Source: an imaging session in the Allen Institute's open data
# Motor cortex when the reward comes anyway

This mouse was meant to earn water with a single neuron. The brighter one chosen cell in its motor cortex glowed, the faster a water spout moved towards its mouth. It was rewarded on 78 of 80 trials, which looks like mastery. Yet on 55 of those 78 trials the cell gave no detectable burst while the spout travelled. Its resting glow was enough to move the spout.

The session therefore shows what the upper motor cortex does when reward approaches almost regardless of what the animal does. The chosen cell gave no convincing sign of learning. Most of the task signal lay in a quarter of the cells, which were continuously active and fluctuated together. One response followed the spout's departure for the whole session. Another accompanied the mouse's movements as the spout returned, and lost its timing when early licking stopped. And one neuron that controlled nothing developed a large response that filled the wait.

## The circuit and the experiment

Layer 2/3 of motor cortex receives input from sensory cortex and thalamus and passes it to the deeper neurons that command movement. A brain–computer interface tests how flexible this circuit is, because the experimenter decides which cell matters. In published work with this task, mice raised the activity of that "conditioned neuron" about 2.2-fold within 40 trials while most of its neighbours changed little, and brief bursts produced most of the spout's travel (Daie and colleagues, bioRxiv, 2026).

Here a five-month-old, water-restricted male was imaged 120 micrometres deep in primary motor cortex, near the top of layer 2/3, at 58 frames per second. The field held 179 cells with usable calcium signals, a sample that favours active cells. The task lasted 15 minutes and was followed by three and a half minutes of rest. Response sizes below are percentages of a cell's baseline fluorescence.

Each trial began with the spout pulling away, followed 0.18 seconds later by a go tone. The spout then returned in 13 steps, and a lick after the last step released water. The gain between cell and spout was lowered twice, at about trials 15 and 26, lengthening the median journey from 3.6 to 4.7 and then 6.7 seconds.

The mouse carried the gene-editing enzyme Cas9 and had received two injections whose contents are not recorded. Some cells were also red, which may mark an edited population. The conditioned neuron was not among them, and the experimenter tentatively called it a control cell. Nothing here can be attributed to a particular gene, and the animal's earlier training is unknown.

## The conditioned neuron had little to gain

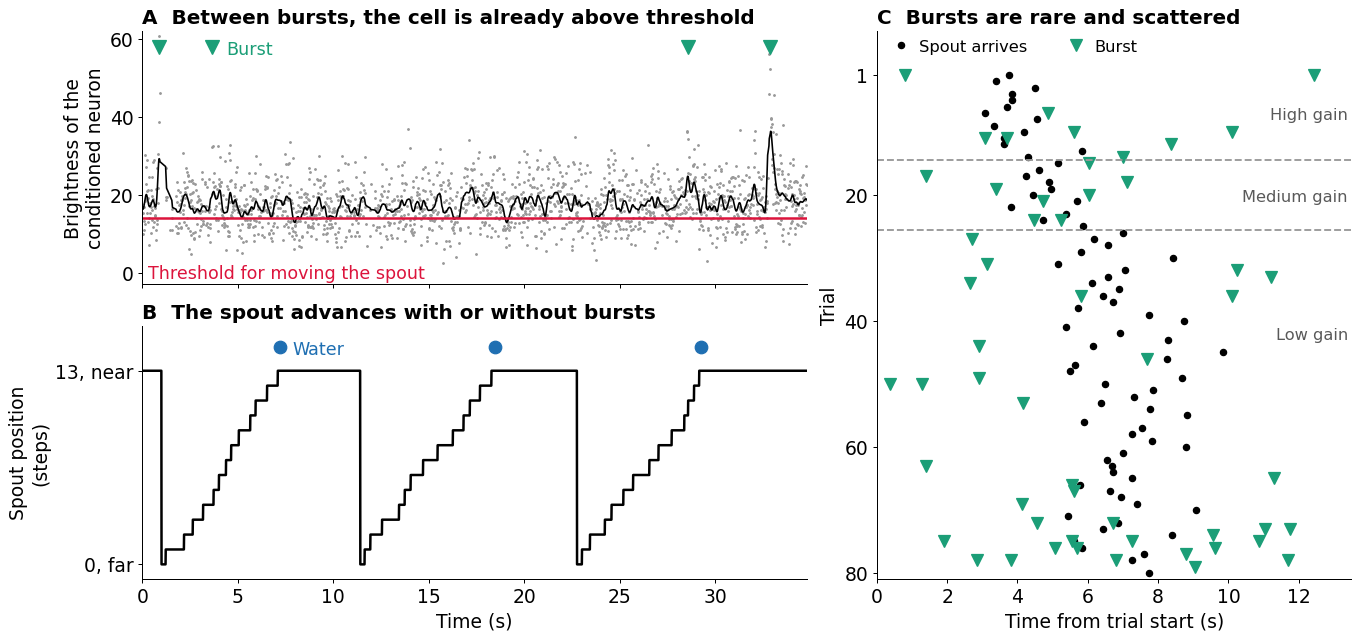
The threshold for moving the spout lay below the cell's resting brightness. The signal exceeded it in 76% of frames early in the session and in 62% near the end, as the tissue dimmed. Resting fluorescence and its frame-to-frame noise kept the spout creeping forward.

The cell was alive and did influence the spout. It fired 54 detectable bursts, or 3.5 per minute. At the lowest gain, journeys containing a burst took 6.3 seconds, against 6.9 without one. But bursts added only about 30 of the session's 1,037 steps, or 3%. Spikes too small to detect may have added more.

The bursts were not clearly aimed at the time when they could help. Thirty of the 54 fell during journeys, which occupied 52% of the session. Nor did the cell compensate for the lower gain. Its rate fell from 4.2 bursts per minute in the first 25 trials to 2.1 in the next 44, although it was mainly bursts between journeys that were lost.

Two observations point the other way. The cell averaged about 6% brighter during the last steps of the journey than earlier in it, but inconsistently, and many other cells also brightened there. And in the final 11 trials its rate jumped to 7.1 per minute, one of the largest rises in the field. This could be the start of late learning. However, only 10 of those 19 bursts came during journeys, and they appeared just as the mouse seemed to lose interest in the water.

The likely explanation is weak contingency. For reward to strengthen a cell's inputs, outcomes must be better when the cell fires than when it does not. Here a burst bought about half a second on a reward that was coming anyway. One session cannot prove that this prevented learning, but it does show that a near-perfect success rate can occur with almost no neural control.

## A quarter of the cells carry most of the task signal

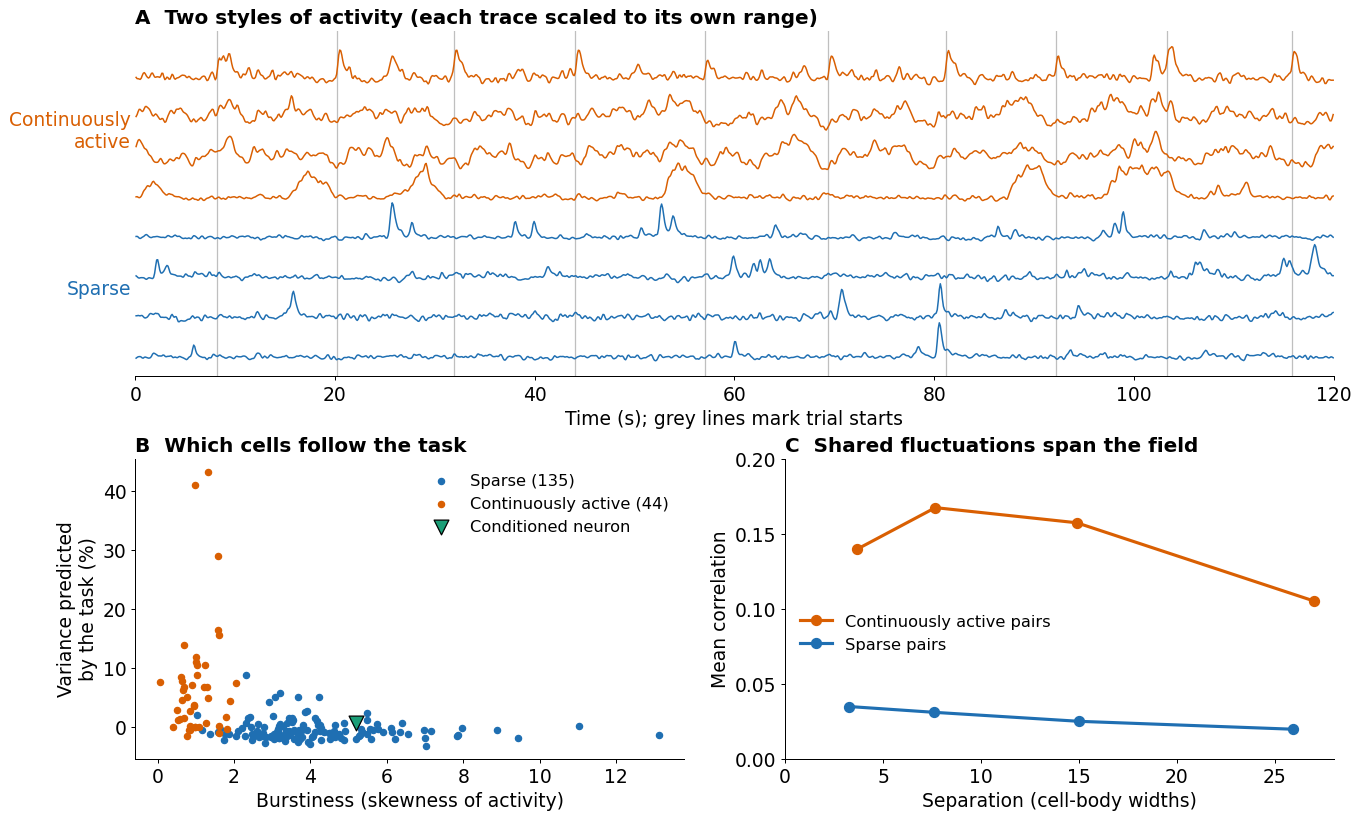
The cells had two styles of activity. Most, 135 of 179, were sparse: a flat baseline broken by a median of 2.7 brief bursts per minute. The other 44 were continuously active, mostly rising and falling in graded waves that lasted seconds. The boundary is not sharp, but the styles tended to persist outside the task. At rest, a cell from the second group showed more sustained activity than one from the first in 84% of pairings.

Trial start, spout position and reward predicted activity on held-out trials better than chance in 36 of the 44 continuously active cells (82%), but in only 36 of the 135 sparse cells (27%). Of the 24 cells in which the task explained more than 5% of the variance, 21 were continuously active, and the best reached 43%. The two groups were about equally bright. Even among cells with the clearest signals, the task explained a median of 0.3% in sparse cells and 7% in continuously active ones. The difference also survived allowance for brain motion.

Part of this contrast is built in, because a cell that responds on every trial will look continuously active. With cells sorted by their activity at rest instead, the task predicted 70% of the most sustained quarter and 34% of the others, and that quarter held only half of the strongly task-related cells.

Half the population, 88 cells, showed no reliable relation to any task event. Of these, 84 were sparse, and they still fired about 2.5 bursts per minute. They may encode movements that were not measured, or have preferences too weak to emerge from some 40 bursts each. Red labelling made no evident difference to burst rate (3.0 against 2.7 per minute), though only 12 red and 4 non-red sparse cells, from different parts of the field, could be compared.

A plausible guess is that the sparse cells are pyramidal neurons and that many of the continuously active ones are inhibitory interneurons. In mouse whisker sensory cortex, superficial excitatory neurons rest at more negative voltages and fire far less than inhibitory neurons (Kiritani and colleagues, PLoS One, 2023). A cell that is already firing can report every small change in its input, whereas a cell far from threshold reports only the largest. No marker confirms these identities here, and the group may well include unusually active pyramidal cells.

## The continuously active cells share one fluctuation

Apart from their average responses to the task, pairs of continuously active cells had a mean correlation of 0.14, five times the 0.026 of sparse pairs. Thirty of the 44 clearly followed a common rise and fall. Three moved against it, dimming when the others brightened.

Distance mattered little. Their correlation stayed between 0.14 and 0.17 out to 20 cell-body widths and was still about 0.1 beyond that. One pair 18 widths apart correlated at 0.67, far too distant to be one cell seen twice. Sparse cells had a weak local preference, falling from 0.035 within five widths to 0.020 beyond twenty. Shared background light could account for some of that small gradient.

Which continuously active pairs were strongly or weakly coupled was much the same during the later rest, with a correlation of 0.83 between the two patterns. This need not mean private partnerships: how closely each cell followed the one common signal explained 87% of the differences between pairs.

The common signal probably reflects movement or arousal, delivered by inputs that spread across the whole field. The group's activity tracked small displacements of the brain, the only available sign of body movement, with a correlation of 0.55. Allowing for those displacements lowered the pairwise correlation from 0.14 to 0.10, so measured motion explains only part of it. The three opposing cells could be inhibited by the rest, but correlations cannot establish a connection.

## The spout's departure triggers a fast, persistent response

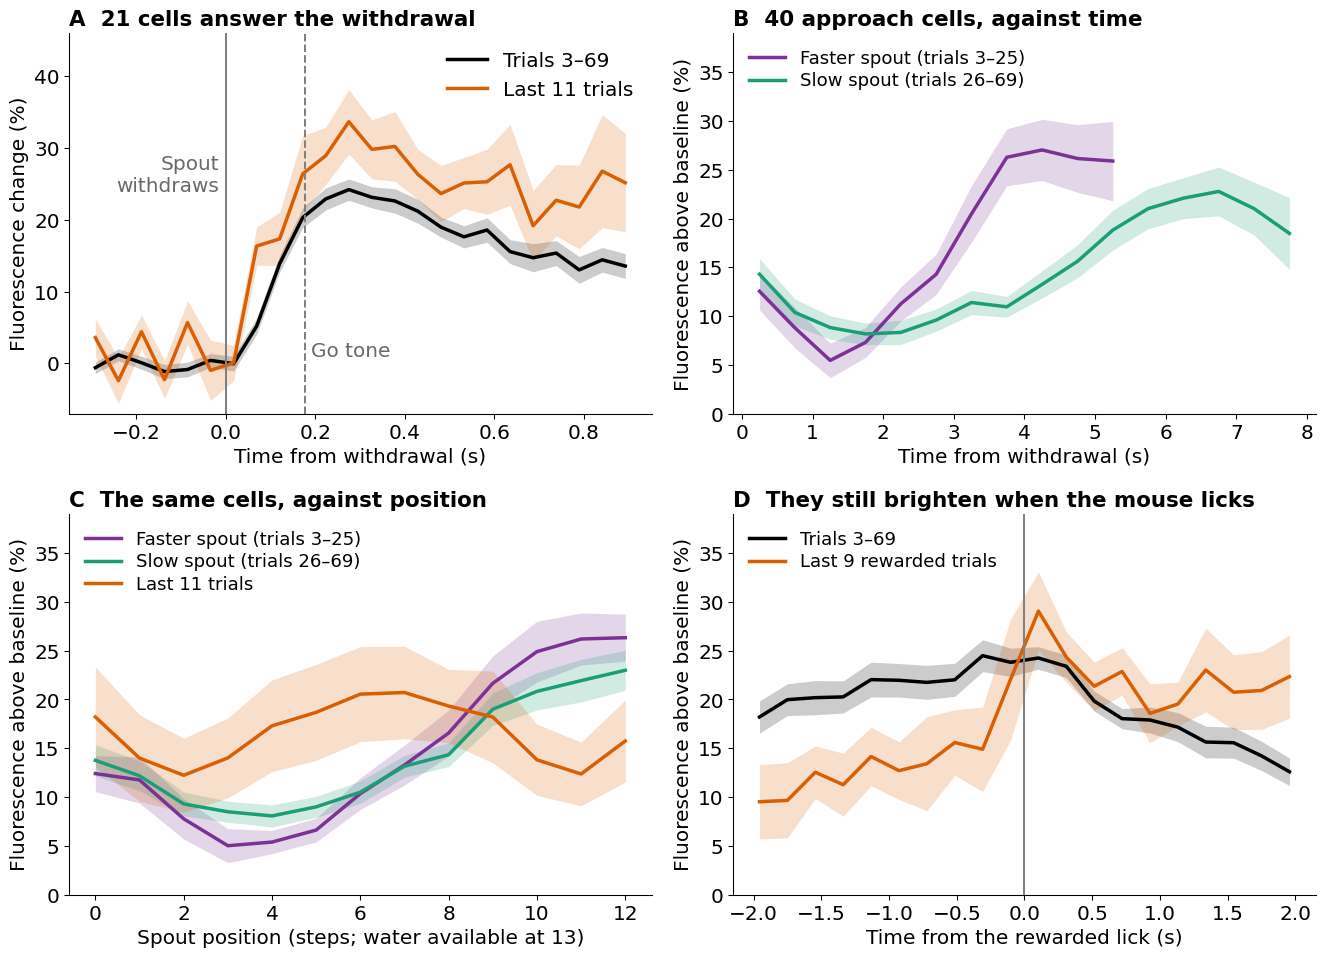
The sharpest event for this circuit was the spout pulling away. Twenty-one cells were excited, 12 of them continuously active, and five were suppressed. Shading in the figure shows the standard error across trials. The excited cells began to brighten within about 90 milliseconds, and 18 of the 21 were halfway to their peak before the go tone. The tone therefore cannot have started the response, although it may add to it.

The strongest cell doubled its fluorescence and responded on 77 of the 78 trials examined. The number of excited cells was unchanged after allowing for brain motion or removing more of the background glow.

The group did not habituate. Its response averaged 20% in the early trials and 26% in the last 11. Single cells drifted in opposite directions: one grew from 67% to 106% while another shrank from 70% to 33%. Slow changes in focus and baseline may contribute to those drifts.

The previous trial left no detectable mark. Neither the length of the last wait nor the amount of licking predicted the next response in any cell. With just one failed journey, the effect of a missed reward could not be tested.

The speed and reliability suggest a sensory input. In the published apparatus, a pole on the spout lets the mouse feel its position with the whiskers. Sensory cortex can act on motor cortex quickly: silencing whisker sensory cortex hyperpolarises whisker motor cortex neurons within about 10 milliseconds (Sreenivasan and colleagues, Neuron, 2016). Touch is thus a plausible trigger, but the sound of the motor or a reflexive flinch could produce the same timing.

## Approach cells follow the mouse's response to the spout

Forty cells, half of them continuously active, grew brighter as the spout came close, and about ten grew dimmer. The rise kept pace with the spout rather than with elapsed time. The group reached half of its rise 2.9 seconds into the faster journeys and 4.8 seconds into the slow ones, but at about the eighth step in both. Among the 24 cells with a rise consistent enough to compare, position predicted held-out activity better than time in 23, although it explained only about 4% of a cell's variance.

The mouse also kept pace with the spout, typically first touching it with the tongue at step 11 or 12 at every speed. The timing of that first lick predicted activity better still, beating position in 27 of 31 comparable cells. Before contact the two did equally well. The rise was also larger on trials with early licks than on those without, 17% against 7%.

The end of the session showed that nearness alone was not enough. The mouse had licked ahead of the spout's arrival on 47 of the first 69 trials, and did so on none of the last 11. Its median delay in collecting water grew from 0.14 seconds to 1.0. On trial 70 it left the spout untouched for 23 seconds, and these cells sat only 5% above baseline, compared with 22% during a usual final approach.

The approach rise disappeared in those last trials, falling from 14% to −1%. Yet the cells had not fallen silent. They averaged 16% above baseline over the journey, against 14% before, and about half of the lost rise came from extra activity while the spout was still far away. They also brightened at each of the last nine rewarded licks, by 12% on average. Their activity had changed its timing, which a shift of focus during trial 70 cannot readily explain.

These cells probably reflect preparing and making movements. Brain motion likewise grew during the approach and stopped doing so in the last trials, and allowing for it removed a quarter to a half of the rise. An optical artefact is unlikely, because the red label, which does not report activity, changed by about 1% at most during the approach. The spout's departure thus drove the circuit throughout, whereas its return did so only while the mouse moved to meet it.

## Water brings a lull

Reward produced no general surge. The sparse cells together fired 2.6 bursts per cell per minute while the spout was far away and 3.4 when it was near. Their rate then dropped by a third, from 3.2 in the second before water to 2.2 about a second after it. The lull was not unique to water, since the rate also fell to 2.2 about a second after the spout withdrew.

Across both groups, 29 cells dimmed after reward and only six brightened, the strongest by 45%. Brain motion subsided at the same time, and allowing for it removed a fifth to a half of the dimming. The simplest reading is that the drive to reach for the spout ends when the water arrives. These data do not require an active inhibitory reward signal, and they cannot separate a response to water from one to drinking.

## The neuron that changed most controlled nothing

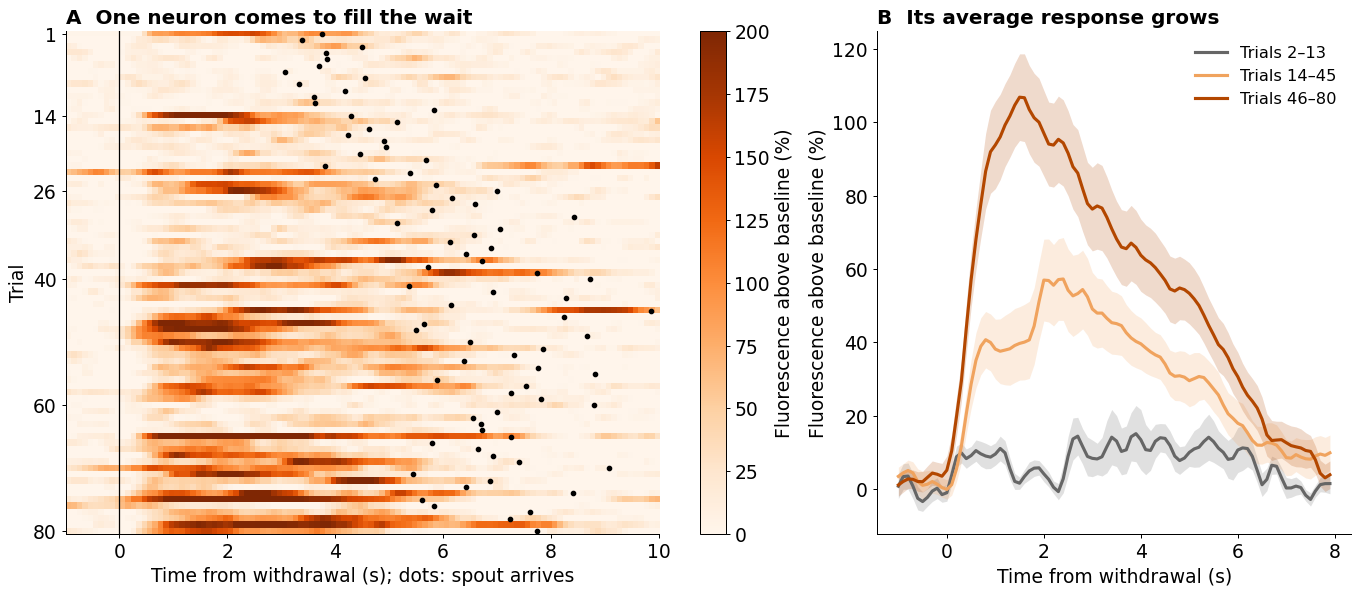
One cell in the continuously active group changed dramatically. On trials 2 to 13 it was nearly silent during the early wait, averaging 7% above baseline. This grew to 46% on trials 14 to 45, and to 92% on trials 46 to 80. It gave a large response, above 40%, on none of the first set of 12 trials, on 11 of the next 32 and on 27 of the last 35.

Late in the session it switched on after the spout withdrew, peaked at 1.6 seconds and stayed above half its peak until 4.6 seconds. By the time water came it was almost back at baseline. It was strongly active for 23% of the late task but only 0.2% of the rest period that followed.

No other cell changed reliably in this part of the trial, and the next largest change was about a third the size. Drift is an unlikely explanation. The cell's resting brightness held steady, the surrounding tissue showed no such growth, and its first large responses appeared between shifts of focus.

It was active when a conditioned neuron would have been useful, although published conditioned neurons gain their activity just before reward, when this cell was fading. It was uncorrelated with the real conditioned neuron (0.01), and its stronger responses brought the spout no sooner.

One guess is that it reflects an effort the mouse made once waits grew longer. Its return on trial 14 directly followed the first unusually slow journey, 5.7 seconds after a run of 2.9 to 4.4. Its responses were also somewhat larger when the animal moved more (0.31). Since water followed almost anything the mouse did, a useless action could have been reinforced by accident.

There is evidence against that story. Waits and responses both grew over the session, but beyond that shared trend a long wait did not predict a larger response on the next trial. The cell also stayed active after the mouse stopped licking early. And it had fired at full strength on the very first trial, as well as in a short recording before the task, so it was re-engaged, not newly recruited. Growing restlessness, or a habit from earlier training, would fit as well as new learning. It is also a single cell, singled out because it stood out.

## What the session adds

In this one mouse, a superficial patch of motor cortex followed the task and the animal's movements while the cell wired to the spout did almost none of the work. Trial-locked activity, anticipation of reward and even a large, selective change in one neuron all appeared with very little contingency between firing and water. None of them alone is therefore proof that an animal is controlling the chosen cell. The open biological question is whether the continuously active minority is the local inhibitory network. If it is, much of what this layer visibly signals about the task is carried by the cells that regulate its output.

